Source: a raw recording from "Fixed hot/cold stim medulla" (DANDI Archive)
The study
The authors image calcium by two-photon microscopy in live larval zebrafish while the water flowing past them is warmed and cooled, to ask how neurons of the medulla represent hot and cold stimuli. Optical planes are recorded one after another, each during its own run of the same temperature sequence.

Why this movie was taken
It is one recording of many and was not chosen for what it shows. Fish 73, 6 days old, nac -/-; Elavl3-H2B:GCaMP6s; plane index 11, aimed at the medulla (neighbouring regions may be included). The indicator is nuclear: each small spot is a nucleus, brighter when its neuron is active. One grey panel, 171 frames, 0-1068 s, each a 6.3 s average, so fast events are blurred; 0.893 µm per pixel. Smoothed, fixed contrast, gamma 0.75, no motion or bleaching correction; focus may drift, and orientation may be rotated or mirrored. Approximate temperatures: about 25 °C at start; cooling 38-84 s (to 20.6); warming 84-111, 139-167 and 199-227 s (to 32.0); cooling 315-427 s (to 20.5), then about 19-20 until 504; warming 504-560 (to 24.5) and 630-669 s (to 30.4); cooling 764-819 (to 25.9) and 876-930 s (to 20.2); warming 976-1015 s (to 26.7); small changes to the end.

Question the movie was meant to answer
Does fluorescence of nuclei in this plane change with water temperature, and if so where and when?

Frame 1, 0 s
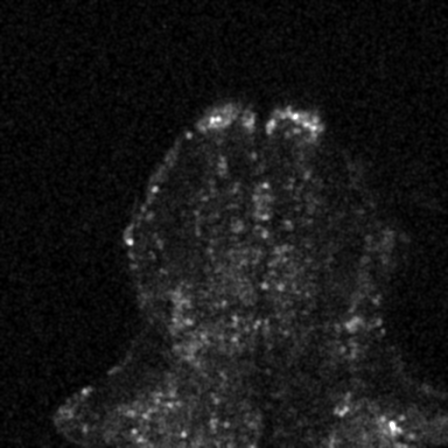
This is the living brain of a 6-day-old zebrafish, in which most neurons carry GCaMP6s tethered to histone H2B. When a neuron fires, calcium enters and spreads to the nucleus, and the indicator brightens there, then fades over seconds. With 6.3 s averages, the movie can report sustained or slowly adapting activity but not individual spikes.

In fish, trigeminal and other somatosensory neurons carry skin temperature into the hindbrain, where medullary circuits process it and relay it towards motor systems. Warming and cooling the water will test whether these nuclei follow absolute temperature, its direction or rate of change, or neither; locomotor drive and arousal could also alter their activity.

The fish is now at about 25 °C, before the first cooling step. The plane cuts a roughly bilateral brain: two bright nuclear clusters flank a midline cleft at one end (the cleft clusters), fainter nuclei run in broken longitudinal rows beside the midline, and lateral groups lead into a broader basal region at the other end. The broad end is probably rostral, because other recordings from this preparation taper towards the spinal cord at the opposite end; the rows then belong to the medulla. Bright spots along the outer edge may be non-neuronal. One frame cannot separate firing from indicator expression or resting calcium, so this is only the baseline.

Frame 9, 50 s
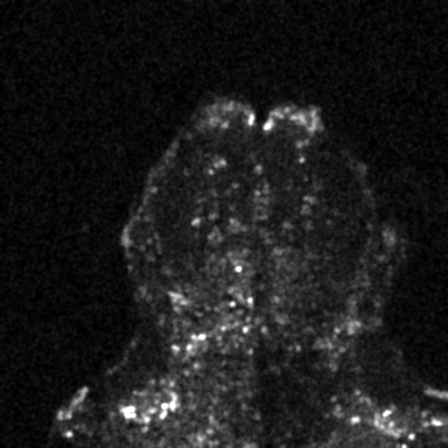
Cooling has probably recruited a subset of neurons, in both basal regions but otherwise mainly on one side of the brain. The water began cooling at 38 s and has dropped only about 1 °C. By 44 s a compact group in the basal region has brightened strongly, and by 50 s both basal regions are about 1.5 times as bright as at 25 s. A nucleus and its neighbours beside the midline, and a row running laterally from them, stand out too on one side. The nuclei around them hold their positions from 31 to 50 s, so calcium entry explains these late gains better than a focus shift.

A response to so small a drop would suit neurons driven by cooling itself rather than by a cold threshold, but with one trial, spontaneous or movement-related activity remains possible. Both basal regions were already rising by 31 s, before cooling. Across the midline, the lateral row and paramedian nuclei change less, perhaps because a tilted plane samples different cells there.

The 0 s frame is a poor baseline: the nuclear pattern shifted over the first 20 s or so as the plane settled, so 25-31 s is safer.

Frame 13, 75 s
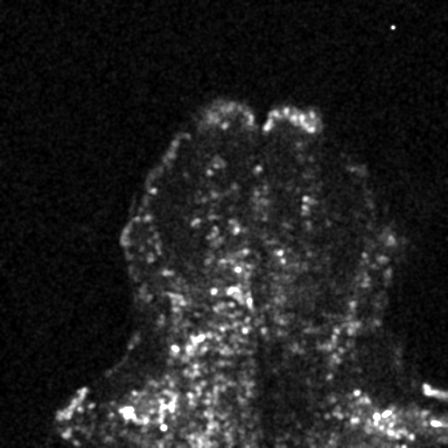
Activity probably spreads through the hindbrain as cooling nears its end, though part of this gain may be a changed plane. The lateral row already bright at 50 s stays bright and adds neighbours by 63 s, so these neurons sustain their calcium through the ramp, as neurons driven by cooling or by low temperature would.

A second, more abrupt step follows. At 63 s the paramedian nuclei are no brighter than at 50 s; by 69 s, near 22 °C, a compact arc beside the midline has lit up, more than doubling in one average, along with two nuclei across it and many nuclei between the arc and the basal region. All of these strengthen by 75 s. The fish may have tried to swim, which could recruit premotor neurons; a stronger cold signal could also drive them.

Outlines of lateral structures changed at the same step, so a small depth shift may have brought new nuclei into focus. The arc, whose unchanged neighbours hold position, is the stronger case for real activity. Both basal regions keep gaining and are by now about twice as bright as at 25 s, so the basal response is bilateral while the arc is one-sided.

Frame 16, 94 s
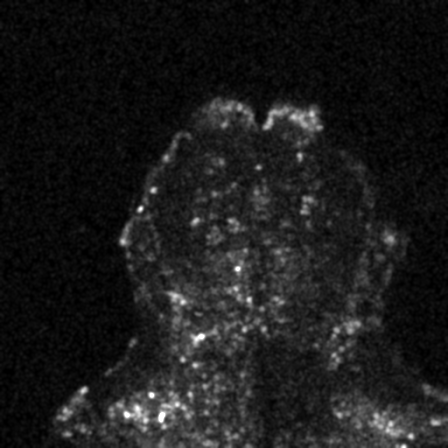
Much of the activity seen late in the cooling subsides as the water turns from cooling to warming at 84 s, although a change of plane contributes. The arc and its paramedian neighbours peak at 82 s, the end of the cooling, are weaker by 88 s and nearly back to their surroundings by 94 s. Both basal groups fade over the same frames, as do the nuclei between the arc and the basal region and the pair across the midline. A decline over roughly 10 s suits firing that stops while nuclear calcium and GCaMP6s decay. The water is probably still only about 22 °C, so real silencing would favour neurons driven by cooling over ones reporting absolute cold.

Loss is uneven: one paramedian nucleus and part of the lateral row stay bright, perhaps through sustained firing or high resting signal. However, the cleft clusters and outer edge also dim or change pattern, lateral nuclei vanish and new spots appear. The tissue therefore probably shifted in depth again, so this fading cannot be attributed to temperature alone.

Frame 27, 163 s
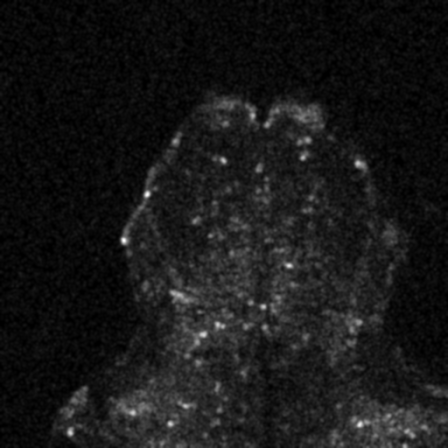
The activity recruited during cooling largely dies away as the water warms, and warming has not recruited a comparable group. The single paramedian nucleus still bright at 94 s is gone by 107 s, apart from a flicker at 126 s, and its neighbours between there and the basal region stay dim. Such silencing would suit cooling-driven neurons.

The bright pair in the lateral row behaves differently: it outlasts the whole first warming step and the pause after it, then weakens between 138 and 151 s as the second step begins. That persistence weakens my earlier reading of these cells as cooling-driven; high resting calcium or expression fits as well, although warming could be suppressing them.

Basal nuclei fade unevenly, with a few still bright at 126 s before the region turns dim and diffuse by 163 s. A few nuclei beside the cleft clusters brighten, but some do so by 119-126 s, during the pause, so warming need not drive them. By 163 s the cleft clusters have dimmed and the outer edge has changed, so slow depth drift probably contributes to the late losses and new spots.

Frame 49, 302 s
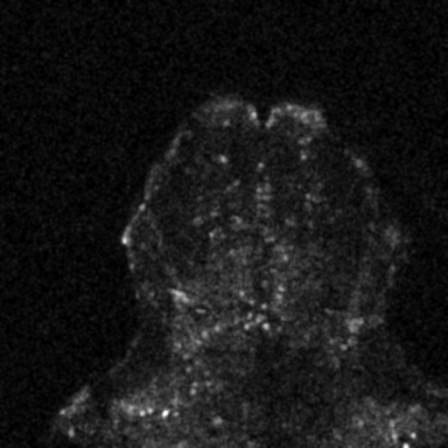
The final warming step probably recruits a burst of hindbrain activity. At 188 s, in the pause between steps, and at 207 s, early in the third, the paramedian nuclei remain dim. From about 214-220 s, as the water nears 32 °C, nuclei light up one after another along one side of the midline, and by 232 s they form a bright chain with a compact lateral group across from it. Nearby midline nuclei and the lateral streak keep their positions, which favours calcium entry, although the changed outer edge means some new nuclei could reflect a depth shift.

By 239 s both groups have faded within a single average, though no cooling is listed until 315 s, so these neurons do not simply report sustained heat. They may respond to warming and adapt, or belong to a brief swim or arousal episode that heat triggered; a spontaneous one is also possible. Warming can therefore coincide with strong recruitment, unlike in the first two steps.

From 239 to 270 s a tight basal cluster on the side of the streak is bright in the steady heat, then fades. The midline cluster persists to 302 s, while other basal nuclei flicker without a clear link to temperature.

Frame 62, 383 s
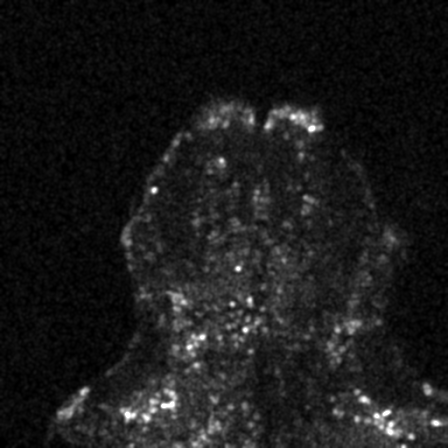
Renewed cooling is accompanied by gradual, sustained recruitment on both sides of the brain, still weaker than the late wave of the first cooling. A short chain of paramedian nuclei, in much the same place as the one at 232 s, flares at 314-320 s, before cooling could plausibly act, and is gone by 327 s. As the water then cools, a lateral pair lights up by 339 s. By 358 s its neighbours, both basal groups and two nuclei near the midline are bright, and most persist while more join by 383 s. One of these midline nuclei is the paramedian nucleus that lit up at 50 s.

Recruitment starts while the water is probably still near 29 °C, and warming had evoked no comparable sustained pattern, so these neurons probably signal falling temperature, perhaps relative to recent heat, rather than absolute cold. Staggered onsets suggest different sensitivities or slow integration.

Nearby landmarks hold position through 358 s, favouring calcium entry. Later changes in the cleft clusters and outer edge may include depth drift, and cooling can itself alter indicator brightness.

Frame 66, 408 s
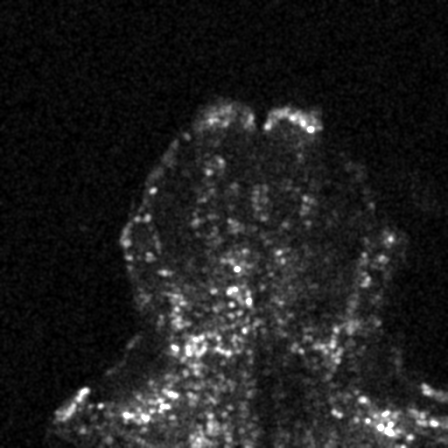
Cooling now recruits a second, larger wave of neurons on top of those already active. Only one lateral nucleus and its neighbours gain at first, but by 396 s the lateral group is brighter and a small arc starts to appear beside the midline. By 402 s the arc is strong and a band of nuclei reaches from the lateral group towards the midline. A fainter counterpart across the midline follows, clearer by 408 s.

The water is probably near 24 falling to 22 °C, close to where the first ramp's late wave appeared. This suggests that some neurons need stronger cold or longer cooling than the early responders, so my reading of falling temperature rather than absolute cold may not fit this later set. Recurrent spread or a motor state could also explain it.

The paramedian nuclei hold position, favouring calcium entry there. However, new lateral outlines appear and some basal nuclei are replaced, so depth drift probably contributes.

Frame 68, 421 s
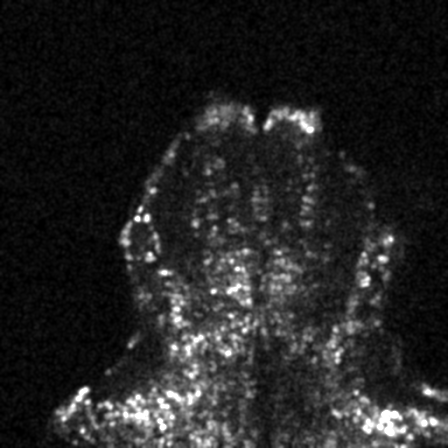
The late cooling wave becomes broader and more bilateral as the water nears its minimum, probably about 21 °C. Across the midline, a paramedian field of many moderately bright nuclei emerges by 415 s and strengthens by 421 s, facing a similar field that fills in around the original arc. Both basal groups gain most between 415 and 421 s, with many nuclei brightening together.

The system is not simply getting brighter: several of the strongest nuclei in the band near the lateral group have dimmed by 421 s, and the arc stands out less. Early participants may be adapting while others are recruited by stronger cold, recurrent excitation or a motor state. These mixed signs argue against a uniform effect of temperature on the indicator.

However, the lateral ring of nuclei and parts of the outer edge also sharpen and brighten at 421 s, so a small depth shift probably contributes to the final step. The far-side paramedian gain, already under way at 415 s among stable landmarks, is the stronger evidence for activity.

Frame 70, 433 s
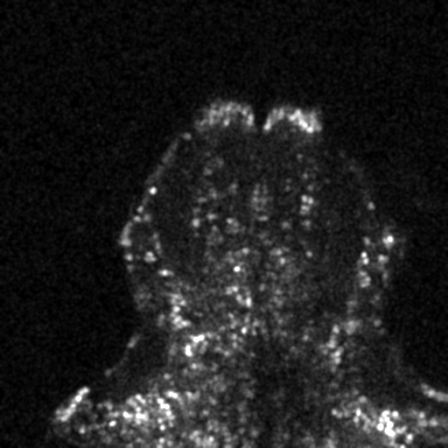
The late cooling wave breaks up even though the water is still cold. By 427 s, as cooling ends, the paramedian fields on both sides of the midline have lost much of their gain, and by 433 s the far-side field is reduced to a few nuclei. The band towards the basal region and both basal groups fade more gradually, the basal groups keeping about two-thirds of their gain at 433 s. H2B-GCaMP6s decays over seconds, so many paramedian neurons probably cut their firing at or shortly after 421 s.

Because the water is then near 20.5 °C, this loss weakens my suggestion that the late set reports stronger cold. Falling temperature with adaptation, or a brief motor or arousal episode, fits better.

Not all neurons stop: the paramedian nucleus that lit up by 358 s stays bright, the arc falls to a lower but still raised level, and the lateral group and a pair beside it also persist, suggesting slower adaptation or high resting signal. The lateral ring fades and the cleft clusters change pattern, so depth drift probably exaggerates both the peak and the loss, although many midline landmarks hold position.

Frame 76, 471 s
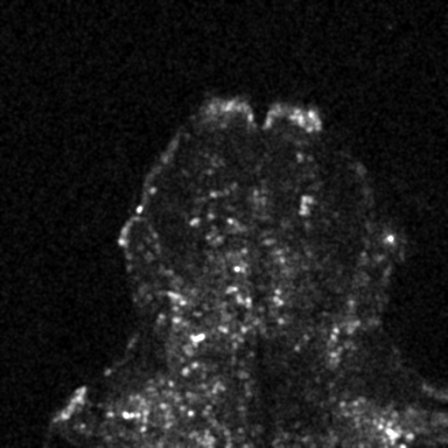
Neuronal activity keeps declining gradually under steady cold (about 19-20 °C), but a small midline set does not. Both basal groups, falling ever since 427 s, have lost most of their gain by 471 s, while the lateral group loses its nuclei nearest the basal region over roughly 20-30 s. This is slower than the paramedian loss after 421 s, so it suits slowly adapting firing rather than a single event ending.

In contrast, the bright paramedian nucleus, the arc beside the midline and a pair on the basal side of the lateral group stay bright throughout, the arc holding a steady level below its peak. Across the midline, two or three nuclei roughly facing the arc strengthen slowly from about 446 s. Such neurons could report sustained cold, though high resting calcium or ongoing motor drive would look similar.

Depth drift is probably also at work: lateral nuclei on both sides fade, bright spots along the outer edge change, and new nuclei appear near the basal region. The peripheral losses are therefore weaker evidence for adaptation than the midline persistence is for continued signal.

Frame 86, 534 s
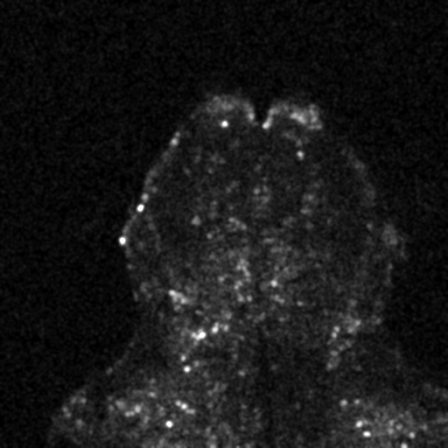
The small midline set stays active through the rest of the steady cold, then quietens over about half a minute once the water starts warming at 504 s. The bright paramedian nucleus, the arc beside the midline and the nuclei facing it across the midline hold their signal to 503 s. The arc and the facing nuclei weaken by 515-521 s, while the paramedian nucleus stays bright until 521 s and is lost among its neighbours by 534 s, when a faint chain still marks the midline. Over a minute of signal in constant cold, fading at only about 21-22 °C, would suit neurons that report sustained cold and are shut off by slight warming, perhaps through inhibition.

The pair on the basal side of the lateral group and the lateral streak stay bright, so high resting signal now seems likelier for them than cold-driven firing.

Depth drift remains a serious alternative: over the same frames the strip at the basal outer edge fades, the opposite lateral spot disappears, and new spots appear beside the cleft clusters, one already by 503 s. New basal nuclei by 521 s are therefore weak evidence of warming-driven recruitment.

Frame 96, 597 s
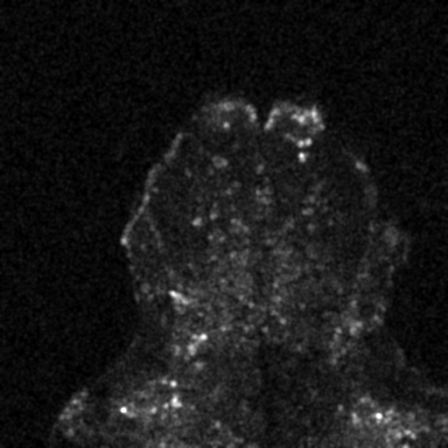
The hindbrain quietens further as the water finishes its mild warming and then holds near 24.5 °C. The paramedian chain and the nuclei facing it across the midline, still visible at 534 s, weaken by 547 s and are largely lost by 553-559 s. They fade while warming continues, so rising temperature does not sustain their firing. Relief from cold, or a brief episode ending, fits better.

The band between the lateral group and the midline loses its inner nuclei over the same frames. A few nuclei close to the midline stand out faintly at 565-584 s and fade by 597 s, but nothing comparable to the cooling waves appears.

The lateral streak and one nucleus of the pair beside the lateral group stay bright, supporting high resting signal. A few basal nuclei brighten by 597 s under steady temperature, with no clear thermal trigger. The outer edge loses its bright spots by 565 s and the cleft clusters change pattern, so depth drift may contribute to losses and gains alike.

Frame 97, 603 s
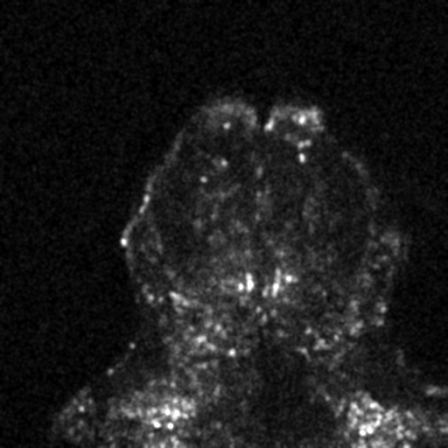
A sudden, bilateral burst of activity probably sweeps the hindbrain while the water is steady near 24.5 °C, over 40 s after warming ended and before the next step at 630 s. Within one 6.3 s average, short columns of nuclei light up on both sides of the midline, scattered nuclei between them and the basal regions brighten, and both basal groups, already slightly up at 597 s, go from sparse to dense.

Abrupt, near-symmetric recruitment without a thermal trigger suits a spontaneous swim attempt or arousal, with premotor and sensory-feedback neurons firing together. Similar regions joined the late cooling waves, so a motor or arousal contribution to those waves becomes more likely.

The tissue also moved, by about half a micrometre in the plane: the outer edge and cleft clusters change, new edge spots appear, and the pair beside the lateral group loses contrast. No other pair of successive averages differs as much. A depth shift, perhaps from the same movement, could have brought some nuclei into the plane, and movement during the average could itself draw the nuclei out into columns. The basal gain is therefore better evidence of firing than the columns.

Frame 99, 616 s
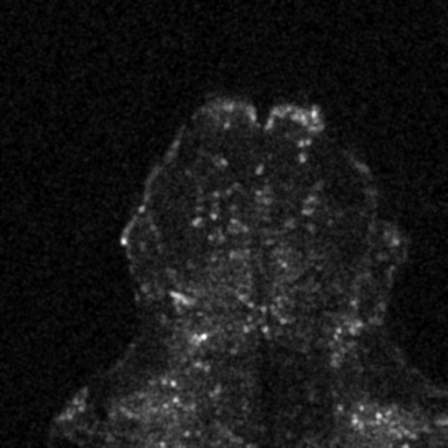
The burst ends almost as fast as it began, while the water is still steady near 24.5 °C. The bright columns on both sides of the midline are gone by 609 s. Nuclear GCaMP6s usually fades over several seconds or longer, so such complete loss between successive averages is hard to explain by neurons falling silent alone. The tissue springs back most of the way and the pair beside the lateral group regains contrast at the same time, so a brief displacement probably brought different nuclei into the plane. A swim attempt could have caused both that movement and real firing.

The basal groups behave differently, thinning from dense at 603 s to weaker at 609 s and sparse at 616 s, which better suits calcium decay after a shared episode.

By 616 s small nuclei near the midline and rows nearer the cleft clusters sharpen modestly. With no thermal trigger and the outer edge still changing, resettling of the plane explains this at least as well as new activity.

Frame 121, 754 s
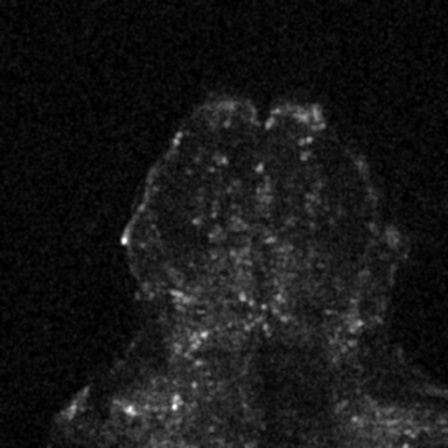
The third round of warming, to about 30 °C (630-669 s), recruits only a few neurons rather than a broad wave. The clearest is a tight basal cluster on the side of the lateral streak: dim at 660-666 s, it switches on at 672-678 s, stays bright to about 722 s, dims by 729-741 s and keeps a couple of bright nuclei at 754 s. A cluster in the same place brightened in steady heat at 239-270 s, so onset soon after strong warming has now occurred twice. Slowly adapting heat-sensitive neurons are possible, but this spot was also bright in both earlier coolings and around 600 s without a trigger, so it is not heat-specific. The opposite basal group stays low, so there is no common basal response to heat.

Three nuclei beside the midline flicker between 666 and 685 s and are gone by 691 s; the pair beside the lateral group dims at 685-691 s, so brief plane shifts may explain both. That pair partly recovers by 710 s.

By 754 s a short chain beside the pair has brightened and small midline nuclei are a little clearer. The water has so far drifted down by less than 1 °C, so a cooling response is unlikely but not excluded; spontaneous activity or drift would also explain it.

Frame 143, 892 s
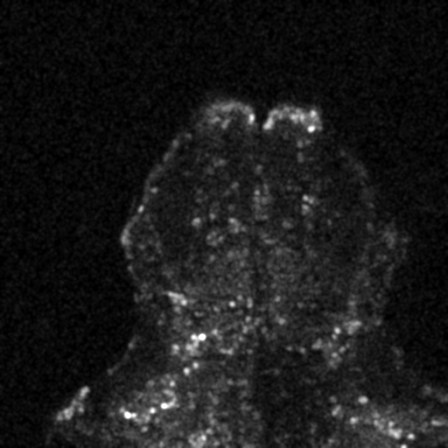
Renewed cooling recruits hindbrain neurons on both sides, but mainly in its second step. While the water falls from about 30 to 26 °C (764-819 s), the response is small: both basal groups gain a few bright nuclei, peak at about 817 s and are back near baseline by 829-842 s, in the pause. The paramedian nucleus of the earlier coolings is bright at 817-823 s, dark at 829-836 s, bright again at 842-848 s and gone by 854 s, so a steady cooling signal does not explain it.

By 892 s, about 16 s into the second step and probably near 23 °C, both basal groups, the group beside the streak and its counterpart across the midline have brightened. The weak first response tempers my earlier proposal that falling temperature from recent heat is enough; cooling into a lower range, a slightly faster ramp or changing arousal may matter.

The streak holds position, favouring calcium entry, but the cleft clusters sharpen at 892 s, so a depth shift may exaggerate the gain.

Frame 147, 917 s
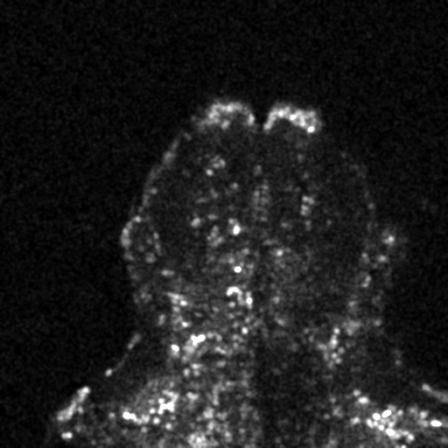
Falling temperature again recruits the midline neurons of the earlier coolings, in a graded build-up. The paramedian nucleus near the arc, on its side towards the cleft clusters, appears faintly at 898 s and is bright by 905 s, when the arc and a nucleus beside the midline emerge. The arc strengthens through 917 s, as does another nucleus nearer the cleft clusters, while the band towards the lateral group fills in and both basal groups gain more members.

The water is probably near 23 to 22 °C at arc onset, close to the 24-22 °C at which the same arc appeared in the first cooling (69 s) and the second (396 s), and the step from 30 to 26 °C did not evoke it. This repeat makes my motor or arousal reading too broad for the arc: a cold-range response, perhaps with slow integration, now fits better, although cold could reliably trigger a motor state. The paramedian nucleus is less selective, having first lit up anywhere between about 27 and 23 °C.

Across the midline, only a few paramedian nuclei brighten. The streak and midline landmarks hold position, favouring calcium entry, but the cleft clusters and lateral rings also brighten by 917 s, so depth drift probably adds to the wider gain.

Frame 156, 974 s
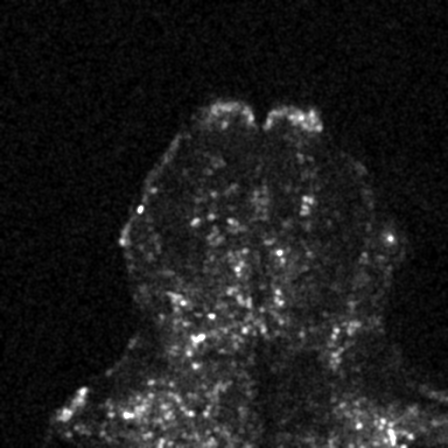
As cooling ends at 930 s, most of the recruited neurons quieten slowly, while a small set across the midline becomes active in steady cold. The band between the lateral group and midline and both basal groups are brightest around 917-936 s, then thin, as expected if falling temperature drove them or they adapt. The arc is near its peak to 930 s, loses about half its gain by 955 s and then holds a fairly steady level to 974 s. It fell to a similar plateau in the previous cold hold, so it probably combines an adapting response to cooling with a smaller sustained cold signal.

Across the midline, the nuclei facing the arc rise from about 924 s, become clear by 942 s and remain bright to 974 s, as similarly placed nuclei did late in the previous cold hold. This repeat suggests a delayed or sustained cold signal.

A lone nucleus on the basal side of the arc brightens progressively to 974 s, although nothing comparable appeared there in the previous hold. The streak holds position, but lateral rings fade and an edge spot appears, so depth drift may contribute.

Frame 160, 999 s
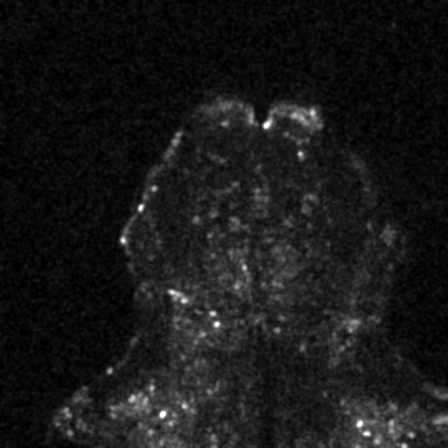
Renewed warming is accompanied by loss of most of the cold-phase activity within about 20 s. The bright pair in the band beside the lateral group weakens by 986 s and has lost its definition by 993 s, when the water is probably only near 22 °C. Across the midline, the nuclei facing the arc fade over the same frames. This repeats the loss seen during the earlier warming from cold, and suits neurons released from cold drive or inhibited by rising temperature.

The midline set does not decline uniformly: small groups on both sides of the midline stand out at 993 s, then nearly vanish by 999 s. So abrupt a loss is fast for nuclear GCaMP6s, and the tissue jumps by about 1 µm in the plane at the same step, so a plane shift probably contributes.

By 999 s the lateral streak sharpens, a second nucleus appears near the lone nucleus seen during the cold hold, and the cleft clusters change pattern. The position of the brain in the plane has followed temperature closely throughout the run, so depth may have followed it too. Repeated cold patterns could then partly reflect repeated plane changes, which weakens my reliance on repetition as evidence for cold coding.

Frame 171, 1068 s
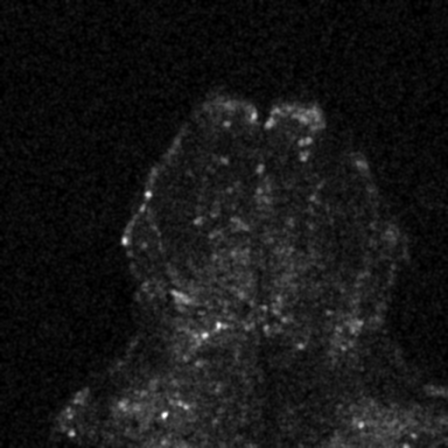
The hindbrain settles into sparse activity as the last warming ends, with no broad recruitment near 26-27 °C. Both basal groups, still bright at 999 s, are dim and diffuse by 1011 s, before the ramp finishes, so rising temperature again fails to sustain their firing. An oblique line of nuclei beside the lateral streak stands out at 1011 s, thins by 1024 s and is lost by 1030 s; two nuclei along it are bright again at 1068 s. The basal group on the streak's side suddenly regains several bright nuclei at 1049 s, and loses most by 1068 s. This falls within a small cooling, of little more than 1 °C between 1033 and 1055 s, so a response to cooling is possible; the same cluster has also brightened without a thermal trigger, so spontaneous or motor-related activity fits as well.

Nuclei beside the cleft clusters and a midline nucleus near them appear by 1011 s and persist while the lateral outline changes, so a lasting plane shift probably contributes.

Overall, cooling coincides with the widest recruitment, especially of the arc and basal groups, whereas warming mostly coincides with quietening. Spontaneous activity and depth drift keep this association, rather than proof, of temperature coding.

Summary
Skin temperature reaches the fish hindbrain through trigeminal and other somatosensory neurons. In this plane, each cooling below about 24 °C coincides with the widest recruitment of neurons, while warming mostly coincides with quietening. In the first cooling both basal groups, a lateral row and a paramedian nucleus brighten by 50 s, an arc beside the midline joins at 69 s, and activity peaks at 82 s before fading as the water warms. The first two warming steps recruit little; a brief chain builds from 214-220 s, peaks at 232 s and is gone by 239 s. The second cooling recruits neurons on both sides from 339 s, peaking at 421 s; the paramedian fields then drop by 433 s while the water is still cold, and the basal groups decline more slowly. A small midline set holds to 503 s and is largely lost by 553-559 s, after warming begins. The third cooling again recruits the arc, from 905 s, and both basal groups; the arc partly adapts, and nuclei facing it last to 974 s. The system also acts without a thermal trigger, as at 603 s. Adaptation, motor state and movement of the plane could each shape these patterns.

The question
Partly. Nuclear fluorescence changes with temperature, most in the arc beside the midline, the nuclei facing it and both basal groups. The best evidence is the arc, which lights up near 24-22 °C in all three coolings (69, 396 and 905 s) and more than quadruples in the second, whereas nucleus-poor tissue gains only about 1.4-1.5 times; cold brightening of the indicator alone therefore does not explain it. Neurons responding to warming are weakly supported: a chain at 232 s, and a basal cluster that switches on after strong warming (239 and 672 s) but also in cooling and in steady water.

However, the brain moves in the plane by about 2-4 µm in step with temperature (correlation up to 0.95 in size), and frames in warm water share outlines that differ in the cold, so the focal depth may be temperature-locked too. Repetition therefore does not prove coding. Other fish and planes of this dataset differ: some brighten most in cooling, others after strong warming. With one fish and one run, absolute cold, falling temperature and a cold-evoked motor state cannot be separated.

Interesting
1. Midline neurons may split cold into early and delayed signals. The arc appears near 24-22 °C in all three coolings but not in the 30-26 °C step, then falls to a plateau in both cold holds; nuclei facing it strengthen late, in steady cold (from 446 s, by 942 s). Confidence: low to moderate. Test: randomized ramps and holds with volumetric, motion-corrected imaging.

2. Nuclei just beside the cleft clusters are distinct at 302, 754 and 1068 s but mostly absent at 471 s. They could be warm-active or cold-suppressed, but one midline nucleus among them was bright during the first cooling, so a depth shift is likelier. Confidence in activity: low. Test: a calcium-insensitive nuclear red marker, imaged alongside GCaMP through the same ramps.

3. Both basal groups brighten together at 603 s in steady water and thin by 616 s, more slowly than the midline columns, which vanish by 609 s as the displaced tissue returns. This could be a shared swim or arousal signal that also contributes to cooling waves. Confidence: low to moderate. Test: tail or motor-nerve recording during imaging, comparing spontaneous and cold-evoked bouts.

